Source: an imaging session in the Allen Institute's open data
# One picture in eight lifts most inhibitory neurons in a patch of visual cortex

A mouse learning a visual task saw eight photographs flashed again and again. For the inhibitory neurons in one patch of its primary visual cortex, seven of them produced about the same overall level of activity. The eighth, picture 62 of the standard set, was different. While it repeated, nearly three quarters of the cells climbed to a plateau and stayed there, even during the grey gaps between flashes. A small, mostly deep group went quiet.

It would be natural to call picture 62 the strongest stimulus, but it may be a weak one. When the task ended and the screen stayed blank, largely the same cells rose and the same cells fell, although a blank screen before the task reproduced only part of this pattern. One reading is that ordinary pictures recruit a few inhibitory neurons that hold down many of the others, and that picture 62 recruits them only weakly. The recording shows the two opposed groups. The connection between them is an inference.

## The circuit and the experiment

Other work has established that cortical inhibitory neurons inhibit each other as well as excitatory cells. Parvalbumin cells broadly follow local excitation. Somatostatin cells favour strong stimuli and inhibit dendrites and other interneurons. VIP cells favour weak stimuli, are active during running, and are in mutual antagonism with somatostatin cells (Millman et al., 2020, eLife). NDNF cells in layer 1 supply slow inhibition to the tips of dendrites and are themselves strongly inhibited by somatostatin cells (Abs et al., 2018, Neuron).

In this five-month-old male mouse, inhibitory neurons of all classes carried the calcium indicator jGCaMP8s. The classes cannot be told apart here, so every assignment of a cell type below is a guess. Eight planes, each 400 µm wide, were imaged about 11 times a second at depths of 44 to 310 µm, from layer 1 to roughly the bottom of layer 2/3. The account rests on 414 stable cell bodies. Activity is the percentage change in fluorescence from baseline (ΔF/F), and differences are given in percentage points.

The session belongs to the training stage that introduces natural pictures. A picture appeared for 250 ms every 750 ms and repeated for a block of typically 10 seconds. Licking when the picture changed earned water. The hour held 4,797 flashes and 273 changes, with no omitted flashes, and 20 seconds of grey screen at each end. The mouse could run on a disc. It reported 92% of changes in the first 28 minutes, when it licked at about 11% of repeats. It reported 48% over the next 13 minutes and 7% after that. Those last few reports came during fast running and may have been accidental touches of the spout.

## 1. A single picture raises most of the population

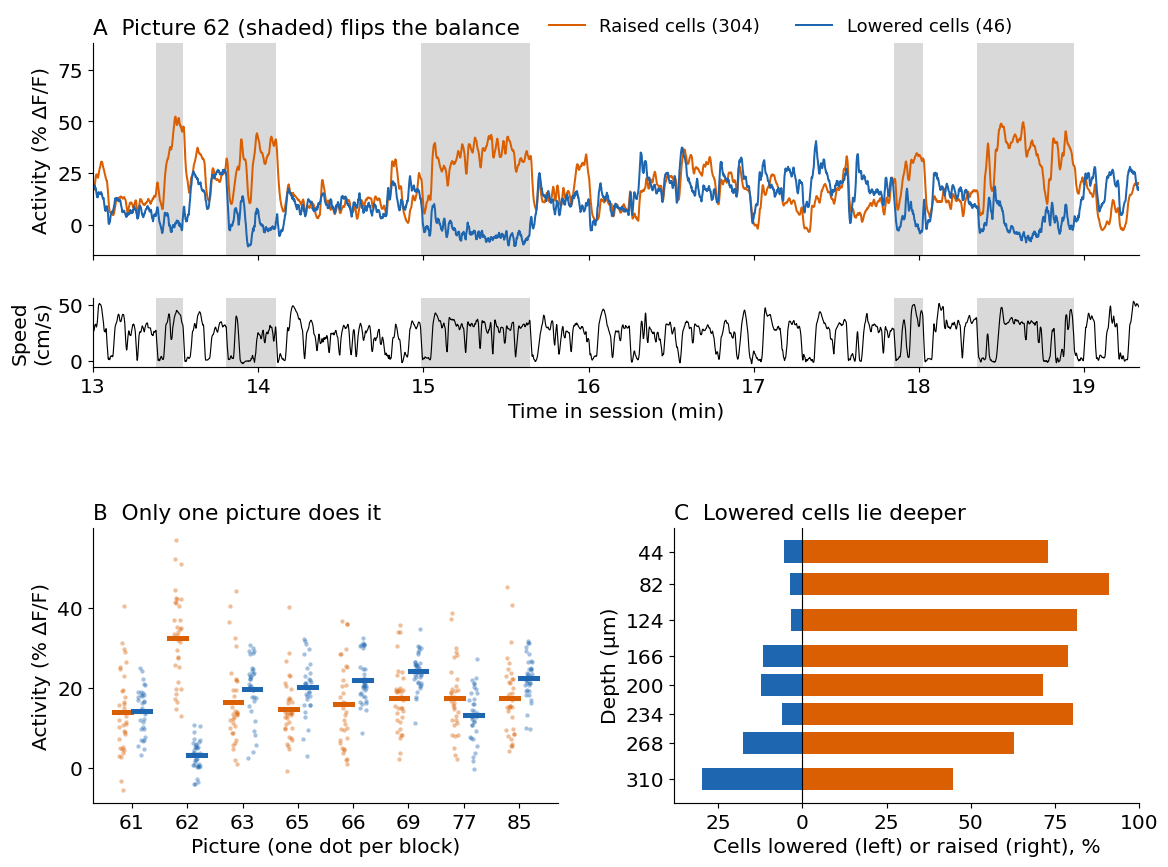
Once a block was three seconds old, the whole population averaged 26% ΔF/F under picture 62 and 14–18% under each of the others. Picture 62 was the best picture for 244 cells (59%), where an even share would be one in eight. With running, licking and slow drift allowed for, it significantly raised 304 cells and lowered 46. No other picture raised more than 100. I will call these two groups the raised and the lowered cells.

The effect was large and dependable. During running, raised cells doubled their activity, from 20% to 40%, while lowered cells fell from 21% to 3%. Cells picked on half the blocks behaved the same way in the other half, rising by 18 points or falling by 16. The size of each cell's effect in the first half of the session predicted its size in the second (correlation 0.91).

The groups were intermingled but graded in depth. Between 44 and 124 µm, 83% of cells were raised and 4% lowered. At 268–310 µm, 55% were raised and 23% lowered.

The obvious alternatives do not account for this. The mouse ran slightly slower under picture 62 (19 against 22 cm/s), which should have reduced activity, and the effect persisted when it stood still. The surrounding mesh of inhibitory fibres, the neuropil, also brightened. But 303 of the 304 raised cells brightened more than their surroundings, and 38 of the 46 lowered cells dimmed even before any correction for that background. So many cells sharing one preference suggests a common input rather than hundreds of independent tunings.

## 2. The rise is a plateau that bridges the gaps

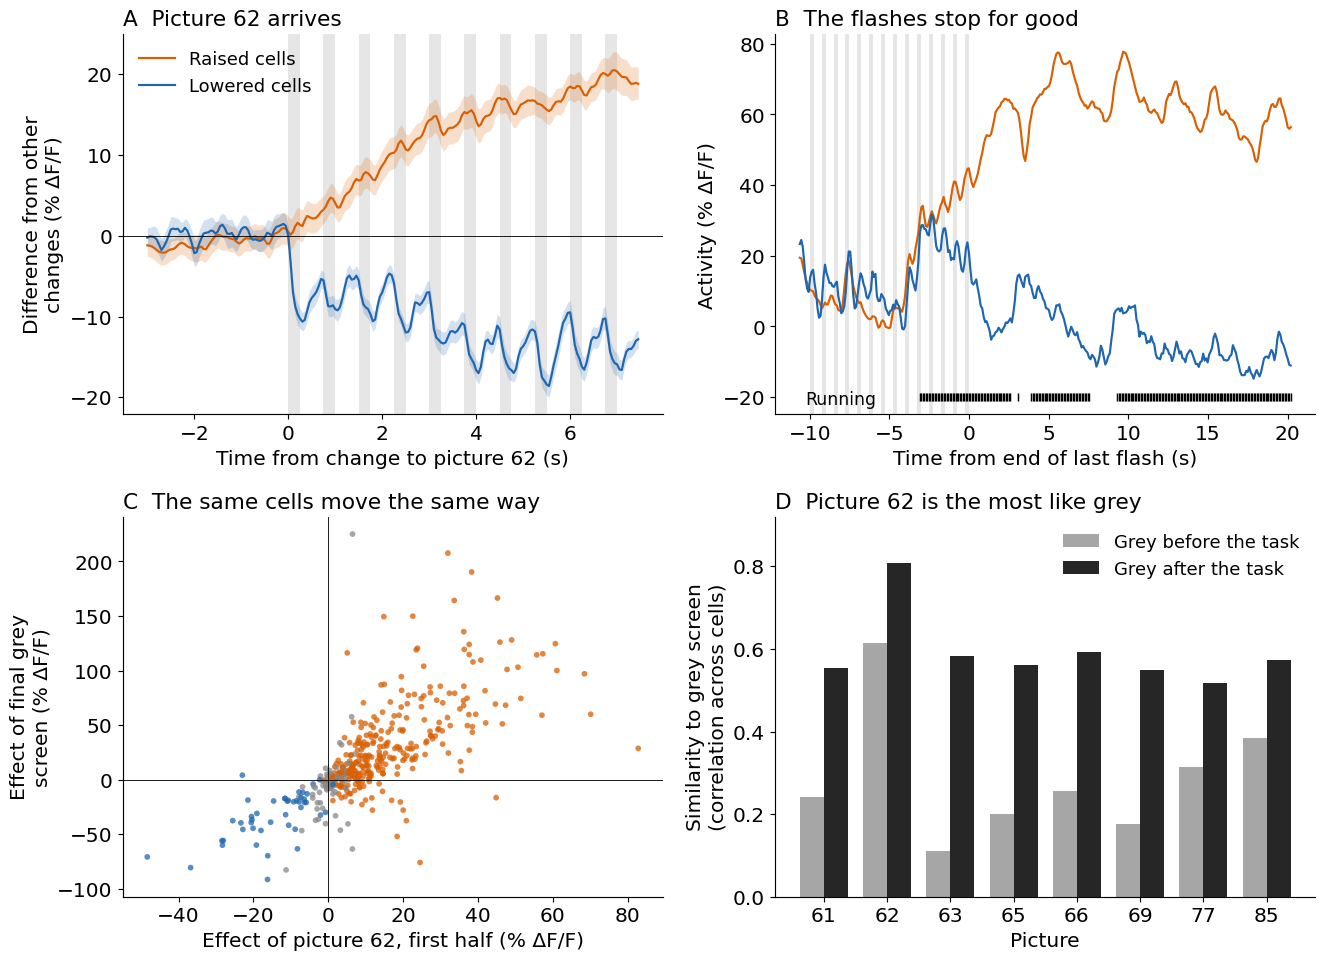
Raised cells did not simply give bigger responses to each flash. Their extra activity was 17 points near the peak of the flash response and 17 points at the end of the grey gap. It built over several flashes, reaching half its height after 2.0 s (95% interval 1.3–2.8 s), and could last through blocks of more than 30 seconds.

Lowered cells showed the difference on the very first flash, within about 0.2 s. They were normally strong flash followers, jumping by 10–13 points for each of the seven ordinary pictures. For picture 62 they jumped by only 5. Across the population, cells that followed ordinary flashes least tended to gain most from picture 62 (rank correlation −0.44).

Calcium lingers after spikes, so a plateau in fluorescence need not mean continuous firing. Firing inferred from the traces was nevertheless 1.9 times higher late in the gaps of picture 62 than in other gaps. When an ordinary picture returned, most of that excess vanished within one flash cycle, while fluorescence took about 1.2 s to fall halfway. The slow build-up is therefore probably part firing and part calcium accumulation. It cannot show that the lowered cells act first.

## 3. The final blank screen produces much the same state

After the last flash the mouse kept running, and the raised cells climbed to 63% ΔF/F. That is twice their level during running with ordinary pictures in the preceding minutes, and higher than in any equally long stretch of the task. Lowered cells dropped from 29% to −4%. In all, 260 of the 304 raised cells rose and 45 of the 46 lowered cells fell.

Each cell's reaction to picture 62 in the first half of the session predicted its reaction to this final grey screen, with a rank correlation of 0.79. The overall pattern of activity under grey resembled that under picture 62 (0.81) more than that under any other picture (0.52–0.59).

The grey screen before the task agrees only in part. It too was closest to picture 62 (0.61, against 0.11–0.38), and the lowered cells were again far below their task level. But a cell's reaction to picture 62 predicted its reaction only weakly (0.3), and the raised cells as a whole were not raised. Those in the upper three planes were more active than under ordinary pictures (25% against 17%), while the deeper ones were less active (7% against 14%). Absence of a picture is thus not enough for the deeper cells. They may need some visual drive, or the final rise may include a rebound from an hour of stimulation. Each grey period happened only once.

A candidate mechanism is release from inhibition. In visual cortex, VIP cells prefer low contrast and somatostatin cells high contrast (Millman et al., 2020). In auditory cortex, intense stimuli suppress NDNF cells, and blocking somatostatin output removes that suppression (Abs et al., 2018). My guess is that the lowered cells are somatostatin cells, and that picture 62 has little contrast in the part of the visual field they cover. The superficial raised cells would then be largely VIP and NDNF cells. The raised group is so large that it probably includes parvalbumin cells too. The pictures themselves were not available to check their contrast.

Two results argue against a simple seesaw. Across the seven ordinary pictures, the two groups showed no trade-off (correlation +0.27, not significant). Pictures 61 and 77 left the lowered cells about 40% less active than the other five did, yet neither produced a plateau. And from moment to moment, with picture and running accounted for, the groups rose and fell together (+0.35). Either shared drive hides the inhibition between them, or both groups inherit their behaviour from excitatory cells that were not imaged.

## 4. Deep cells follow flashes, and superficial cells change slowly

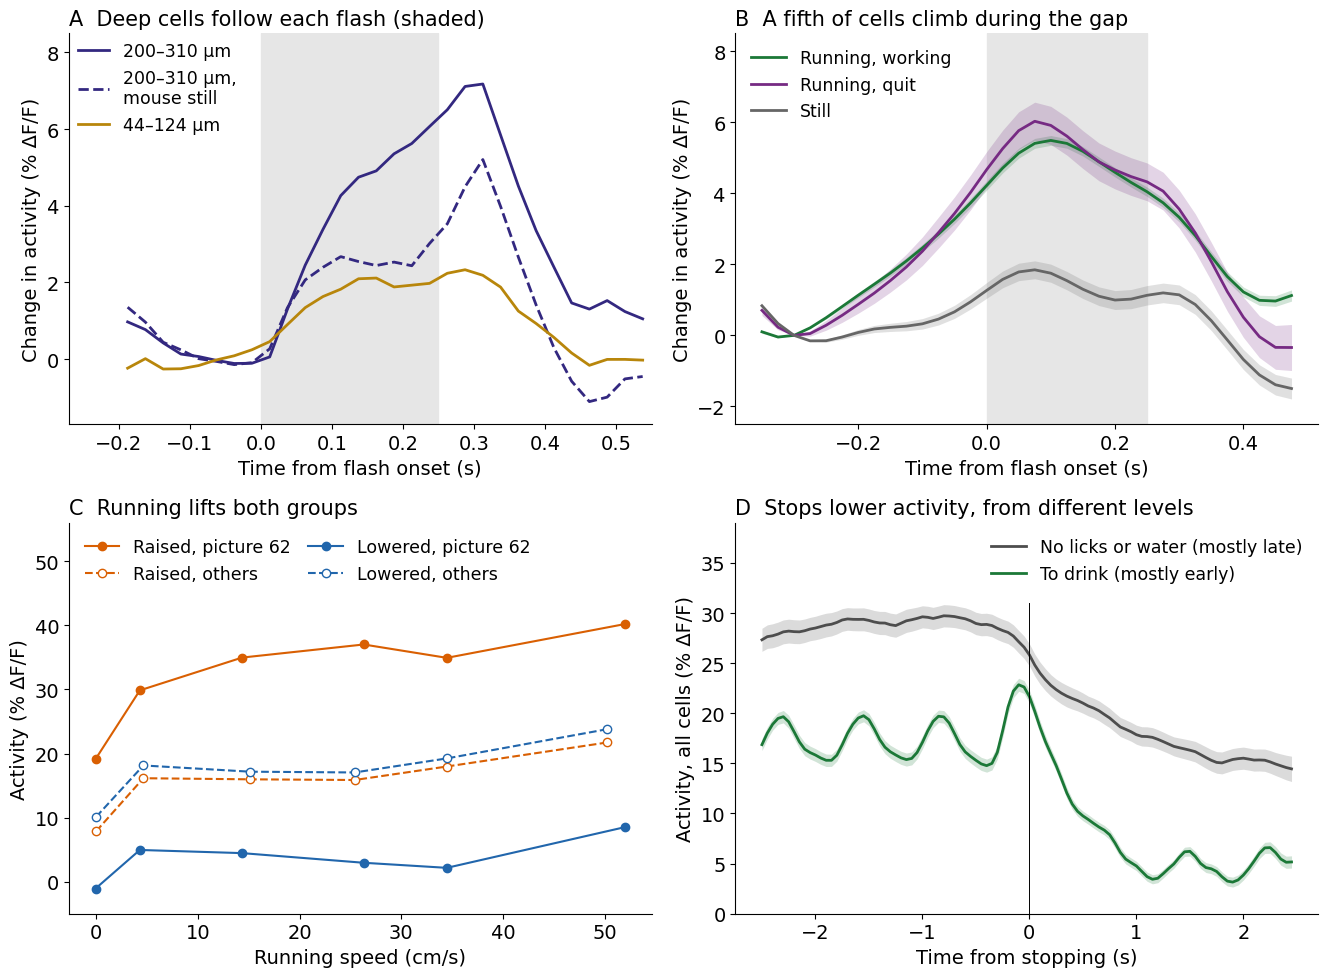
Repeated flashes drove 339 cells (82%) and suppressed 25 (6%). The response peaked about 0.28 s after onset, just after the picture vanished. It averaged 6.4 points at 200–310 µm and 2.4 points at 44–124 µm. When the mouse stood still, the deep response came in two steps of similar size, one as the picture appeared and one as it vanished. About 50 cells showed this second step clearly, including a fifth of the deep cells. It may be a brief response to the picture's disappearance or a delayed second wave of the onset response. Only 15 cells went on rising further into the gap.

Superficial cells also fluctuated more slowly. Their activity stayed correlated with itself for about 3.1 s, against 1.9 s in the deepest plane. This fits a shift from VIP and layer 1 cells near the surface to parvalbumin and somatostatin cells below, although differences in calcium handling could contribute.

Activity was dense at all depths. Nearly every cell (412) distinguished the pictures, but by degree. On a sparseness scale where 0 means equal activity for all pictures and 1 means activity for only one, the median cell scored 0.15, and only three exceeded 0.5. A typical cell had 0.9 detected calcium events a second, and 46% of cells had one in any given flash cycle. The largest tenth of a cell's events carried 31% of its total. These cells seem to adjust an ongoing rate, as expected of neurons that pool many excitatory inputs.

## 5. The climb before each flash does not need the task

Eighty-seven cells (21%) increased their activity during the grey gap, before the next flash arrived. They made up 31% of the superficial cells and 16% of the deep ones, and 74 of them were raised cells. Similar ramps are known in VIP cells of mice viewing familiar pictures (Garrett et al., 2020, eLife), and it is tempting to read them as anticipation.

Here the ramp depended on movement more than on effort. Over 0.2 s late in the gap, these cells gained 2.9 points while the mouse ran and worked. They gained 3.6 points while it ran after giving up the task, and 1.1 points while it stood still. The ramp may be a small version of the grey-screen rise: each flash knocks the cells down, and running drives them back up. Without omitted flashes, this session cannot separate such recovery from an automatic timing signal.

## 6. Running lifts both groups, and stopping explains part of the dip at reward

Running increased activity in 355 cells (86%) and decreased it in 17. It lifted both groups, including 37 of the 46 lowered cells, and much of the gain came with the first few centimetres per second. This agrees with the finding that running activates all three main inhibitory classes during visual stimulation (Pakan et al., 2016, eLife). In held-out stretches of the session, running and licking uniquely explained 20% of the median cell's variance from flash to flash, and picture identity 11%.

The two influences reinforced each other. Picture 62 added 20 points to the raised cells during running and 12 during stillness (95% interval for the difference, 1–14). That is what one would expect if running supplies the drive and the picture sets how much of it is held back.

When the mouse stopped to drink, 369 cells (89%) became less active, and the population fell by 12.8 points within about two seconds. This looks like suppression by reward. Yet 99 stops with neither licks nor water also produced a fall of 12.8 points, in largely the same cells (correlation 0.75). The two falls were not equivalent, however. Drinking took the population from about 17% to 5%, whereas the other stops, which came later in the session, took it from about 29% to 17%. From the same starting level, drinking lowered activity by about 6 points more, so reward or drinking may add a suppression of its own. A further 26 stops with unrewarded licking produced a fall of only about 4 points.

Just 14 cells rose during drinking, seven of them in the deepest plane. Reward activates most VIP cells across the cortex during early learning of an auditory task (Szadai et al., 2022, eLife). No such widespread rise appeared here, although the loss of running drive could have hidden one.

## 7. The cells keep registering changes after the mouse gives up

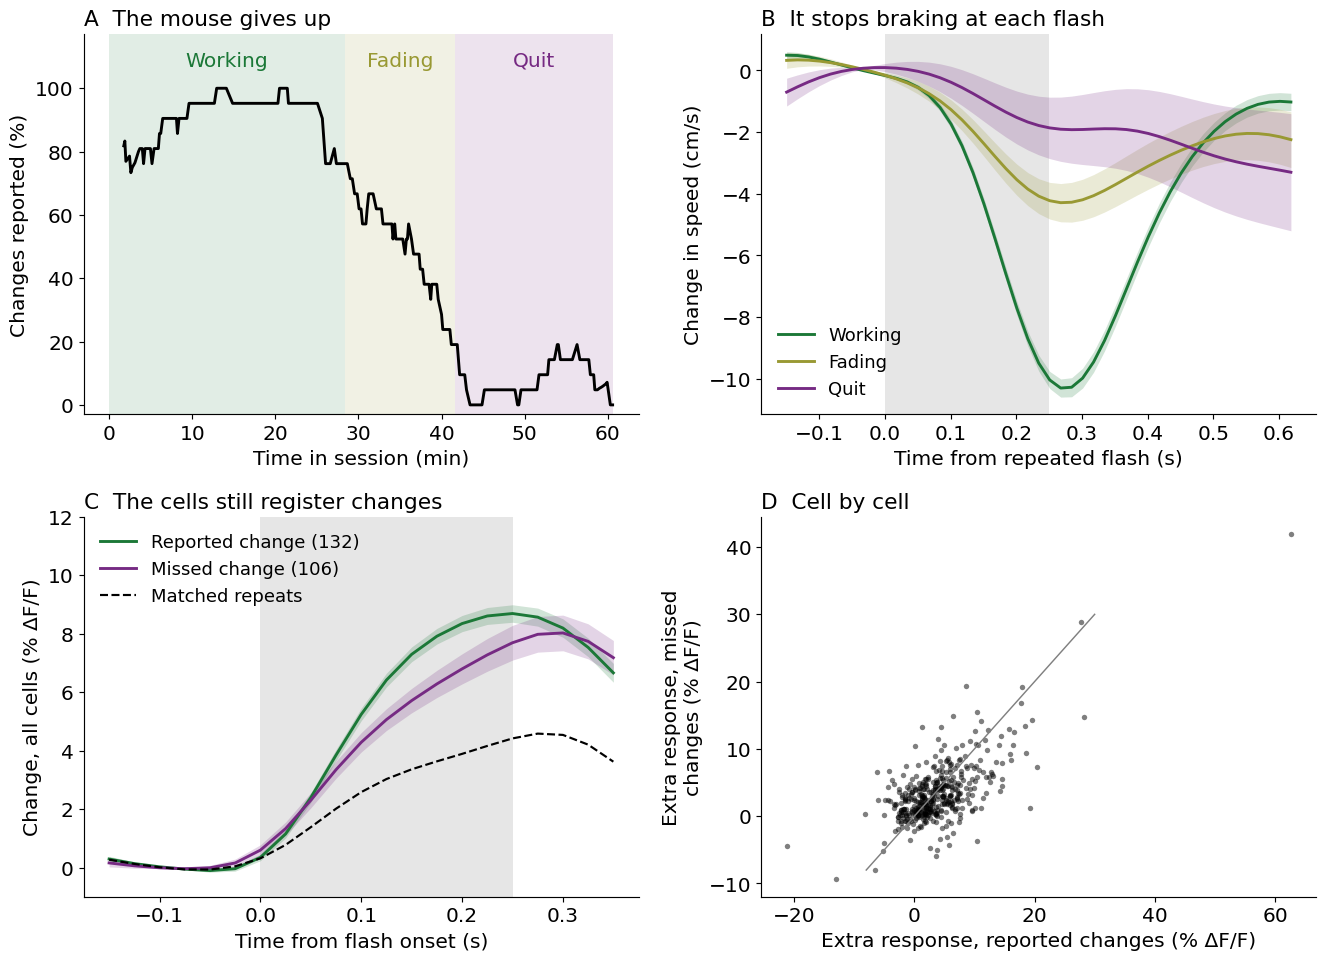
While it was working, the mouse braked at repeated flashes even when it did not lick. From about 36 cm/s it slowed by 10 cm/s, reaching its slowest 0.27 s after onset. The braking shrank to 4 cm/s as performance faded, and to an unreliable 2 cm/s after it quit. It was probably preparation to stop and lick. The flash responses of the driven cells did not fade with it: during running they were 6.6 points early and 7.9 points late.

A changed picture evoked 8.5 points across the population, against 4.7 for repeats matched for picture, running state and period. The increase was significant in 210 cells, and five showed the reverse. The extra response was 3.9 ± 0.3 points for reported changes and 3.5 ± 0.6 for missed ones (mean and standard error). Responses to missed changes appeared to rise a little later, but that difference vanished when only running trials were compared. Repeats that drew a mistaken lick carried no extra response.

The pattern across cells was partly preserved too. A readout trained on the first 28 minutes ranked a later reported change above a repeat 87% of the time. For later missed changes it did so 78% of the time, where chance is 50%. The extra response therefore follows the stimulus far more than the decision. On missed trials it was gone by the second flash, which suggests fast adaptation of the inputs carrying each picture. The mouse, which earned about 1.4 mL of water, probably stopped responding through satiety rather than through a failure of visual cortex.

The working mouse saw picture 62 well enough, reporting 12 of 13 changes to it and all 13 changes away from it. The picture it missed was 77, with 7 of 13 changes reported against 95 of 98 for the rest. As performance faded, however, it reported only 1 of 9 changes to picture 62 and 1 of 7 to picture 77, against 27 of 45 for the others. It had also braked less for picture 62 (4 cm/s, against 11–13 for five of the others). These small samples would fit a faint picture. But the mouse also braked little for pictures 66 and 77, which produced no plateau.

## What one session can support

This is one patch of cortex in one mouse on one day. A neighbouring patch, viewing another part of each photograph, might single out a different picture. No pupil or eye measurements were available, so running is the only index of arousal, and a shift of gaze or arousal peculiar to picture 62 cannot be excluded.

The tissue drifted during the hour, by up to about 10 µm in depth and enough sideways to make cells at the edges appear or vanish. Those cells were left out. The raised cells' activity during running still doubled over the session, and drift cannot be separated from a real change of state. The effect of picture 62 stayed at 19–24 points throughout. Cells lying above one another in different planes showed no sign of being the same cell counted twice.

The firm result is that pictures matched for average brightness can hold the local inhibitory network in very different states, for as long as they keep repeating. If the proposed mechanism is right, the lowered cells should prove to express somatostatin, and silencing them should produce the plateau under any picture.

